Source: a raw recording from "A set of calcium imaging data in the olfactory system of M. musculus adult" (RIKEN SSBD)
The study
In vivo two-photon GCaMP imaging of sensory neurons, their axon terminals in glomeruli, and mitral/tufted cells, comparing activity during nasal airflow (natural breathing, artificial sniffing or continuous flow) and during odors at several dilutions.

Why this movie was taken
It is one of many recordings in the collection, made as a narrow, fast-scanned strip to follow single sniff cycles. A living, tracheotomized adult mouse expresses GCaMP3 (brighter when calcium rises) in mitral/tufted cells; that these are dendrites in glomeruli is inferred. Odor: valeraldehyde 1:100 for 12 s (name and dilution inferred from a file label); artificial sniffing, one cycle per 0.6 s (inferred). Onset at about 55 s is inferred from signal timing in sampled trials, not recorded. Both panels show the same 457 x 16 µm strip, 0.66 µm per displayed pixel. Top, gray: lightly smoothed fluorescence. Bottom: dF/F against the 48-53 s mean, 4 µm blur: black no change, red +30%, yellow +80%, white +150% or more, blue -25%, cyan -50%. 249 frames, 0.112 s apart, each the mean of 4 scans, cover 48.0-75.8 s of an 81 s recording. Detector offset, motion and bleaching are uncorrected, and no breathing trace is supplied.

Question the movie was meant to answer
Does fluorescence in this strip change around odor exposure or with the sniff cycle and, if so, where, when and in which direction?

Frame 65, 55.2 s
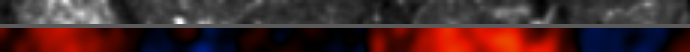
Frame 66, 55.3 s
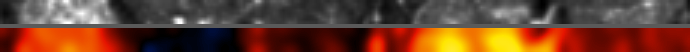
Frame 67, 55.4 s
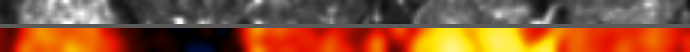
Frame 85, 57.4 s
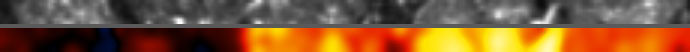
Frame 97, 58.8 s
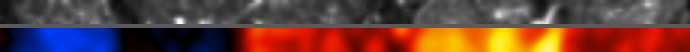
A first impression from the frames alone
The glomerulus with the earliest odor crest loses its response sniff by sniff, then loses its airflow rhythm too: possibly a very sensitive input driven into silence. Seen: this neuropil is recruited with the leading neuropil at 55.2 s and then crests about 0.1 s before it. Its crests step down by roughly similar amounts (about +55, +42, +25, +10, -2% from 56.0 to 58.3 s). It then sinks to about -40% with almost no sniff ripple until about 69.6 s, while neuropil across the gap stays near baseline. Known: strong odor can adapt olfactory sensory neurons or push them into depolarization block, and presynaptic GABA-B inhibition can reduce their glutamate release. Inference: an early phase, brief excitation and loss of both odor and airflow drive would fit a high-affinity receptor channel whose sensory neurons stop firing, rather than a glomerulus inhibited because it is poorly tuned. If so, suppression of output could mark one of the best-tuned inputs at this concentration. Lateral or periglomerular inhibition remains a real alternative.

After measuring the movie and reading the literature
An odor excites, then silences, one smell unit
In one mouse smelling a strong odor, one early-responding patch of smell-circuit dendrites fades over about five sniffs and then loses nearly all of its sniff rhythm until about 2-3 seconds after the odor ends, in all four repeats at one site, but these movies cannot say whether the nose cells stop signalling or the brain circuit inhibits the patch.

What cannot be decided comes first: no dose series, sensory-axon movie, glutamate signal or GABA block was available, so the cause of the silencing is untested.

What is seen. A bright patch of neuropil (A) rises with the first odor sniff, crests at +56, +43, +26, +9 and -2% over five sniffs, then sinks to about -43% and starts back 2-3 s after the odor. Its sniff-frequency ripple falls from 10.3±0.3 to 0.2±0.1 points while D, the strongest responder, shows 13.0 by the same fit. Its detrended SD at any frequency falls from 7.50 to 0.54. The gap neighbour stays near baseline, then rises about 9% after odor. Excitation followed by suppression recurs in 4 of 4 trials; ripple loss is nearly complete in 3 and partial in the fourth (-34%, ripple 1.8 left of 8.8). All are one field in one animal. Drift (≤0.6 px), saturation, duplicated frames, scan averaging and baseline division do not account for it.

What went against the first reading. A leads D by 58±13 ms early in odor but by 64±8 ms before it, so the crest lead is mostly a standing offset. D advances against the far neuropil E as much as A does. D also undershoots and loses its ripple after odor, in 4 of 4.

Which cause fits best (inference). Failing excitatory input is somewhat favoured, at about 55%. Mean and rhythm fall together, and suppression outlasts D's response. The returning rhythm is early against E in 4 of 4 trials (shifts of -114, -97, -90, -53 ms, shrinking to -28 to -44 ms); an unchanged waveform on the same ramp gives at most 7 ms. This could mean residual odor driving recovering input, but E itself moves by 50-60 ms against C in 2 of 4 trials. Larger D responses go with weaker suppression of A, but over four ordered trials, with D's resting signal lower in the last. D, equally early and more strongly driven, is not silenced during odor. Inhibition within the glomerulus or from outside the strip remains a full rival at about 37%, and an indicator floor may hide some rhythm.

Prior work. The nearest paper opened, PMC8059884, reports adapting and biphasic glutamate responses, with suppressed M/T calcium accompanied by suppressed glutamate. PMC11908152 finds that sensitive glomeruli lose output at high dose, and credits inhibition. PMC7198493 shows depolarization silencing in OMP knockouts, not heterozygotes. What remains is the near-complete rhythm loss and its early-phase return. The source paper could not be opened and may plot this trace.

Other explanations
Lateral or intraglomerular inhibition building over seconds (about 37%). For: PMC11908152 attributes loss of output at high dose, greater in more sensitive glomeruli, to circuit inhibition; other neuropil is strongly active; D is quiet after its own excitation. Against: A deepens while D declines; suppression outlasts D; the gap neighbour is not suppressed. The missing sniff-locked trough in A is weak evidence, because slow inhibition or an indicator near its floor would hide one. Glomeruli outside the strip are not excluded.

Presynaptic GABA-B or dopamine inhibition of terminals: fits everything here, not separable from sensory adaptation, and counted in the best explanation.

Odorant as partial or inverse agonist (about 5%). For: A is bright at rest. Against: clear initial excitation and slow decline.

Indicator floor hiding residual rhythm: possible contributor to ripple loss, and not excluded because the offset is unknown. It cannot produce the fall in mean.

Motion, focus, bleaching, saturation or display processing (<3%): shift ≤0.6 px, recovery within the recording, local to A, 4/4 trials. Averaging 4 scans (0.112 s) still samples the 0.6 s cycle more than five times, and D keeps its ripple under the same processing. Baseline division cannot remove a rhythm from A alone during part of a trial. A blood-absorption change is unlikely for a local fall with rhythm loss, but was not measured.

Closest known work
PMC8059884 (passages opened), nearest. Same: mouse M/T glomerular imaging with repeated inhalations; adapting, suppressive and biphasic glutamate responses (biphasic 3.5% of pairs); some steady responses become strongly adapting at higher concentration; suppressed M/T calcium nearly always with suppressed glutamate; sensory adaptation offered as one cause. Differs: odor 3-4 s; the passages I read do not describe loss of airflow ripple after excitation or its phase on return.

PMC11908152 (passages opened). Same: M/T glomeruli losing output at high dose tend to be the sensitive ones. Differs: a comparison across doses, said not to be rapid adaptation; explained by inhibition.

PMC4585128 (passages opened). Same: glomerular responses fall after prolonged odor, with the cause placed in the periphery. Differs: wide field, 30 s odor, later test odors.

PMC7198493 (passages opened). Same mechanism: sensory neurons silenced by sustained depolarization, including under mechanical puffs. Differs, and counts against the block idea in normal mice: silencing is in OMP knockouts, while heterozygotes keep firing in slices.

Lecoq et al. 2009 (PMC6666444, not open): known only as cited in the papers above.

PMC7335155 (abstract only): antagonism in sensory neurons.

Left as new: near-complete loss of airflow rhythm after excitation, and its early-phase return, in one glomerulus.

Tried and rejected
Rejected as cause: saturation and duplicated frames, lateral drift in all four movies, colour clipping (gray panel agrees), a wrong sniff frequency (any-frequency SD), and phase bias from the recovery ramp (simulation and three polynomial orders).
Rejected as evidence: the 0.1 s lead as an odor effect, and airflow-rhythm loss as unique to A. D's phase after odor was not used because its ripple is near the noise. A-D covariation across trials is kept only as weak evidence. Searches for dose-dependent silencing of high-affinity mouse receptors found only the papers listed.

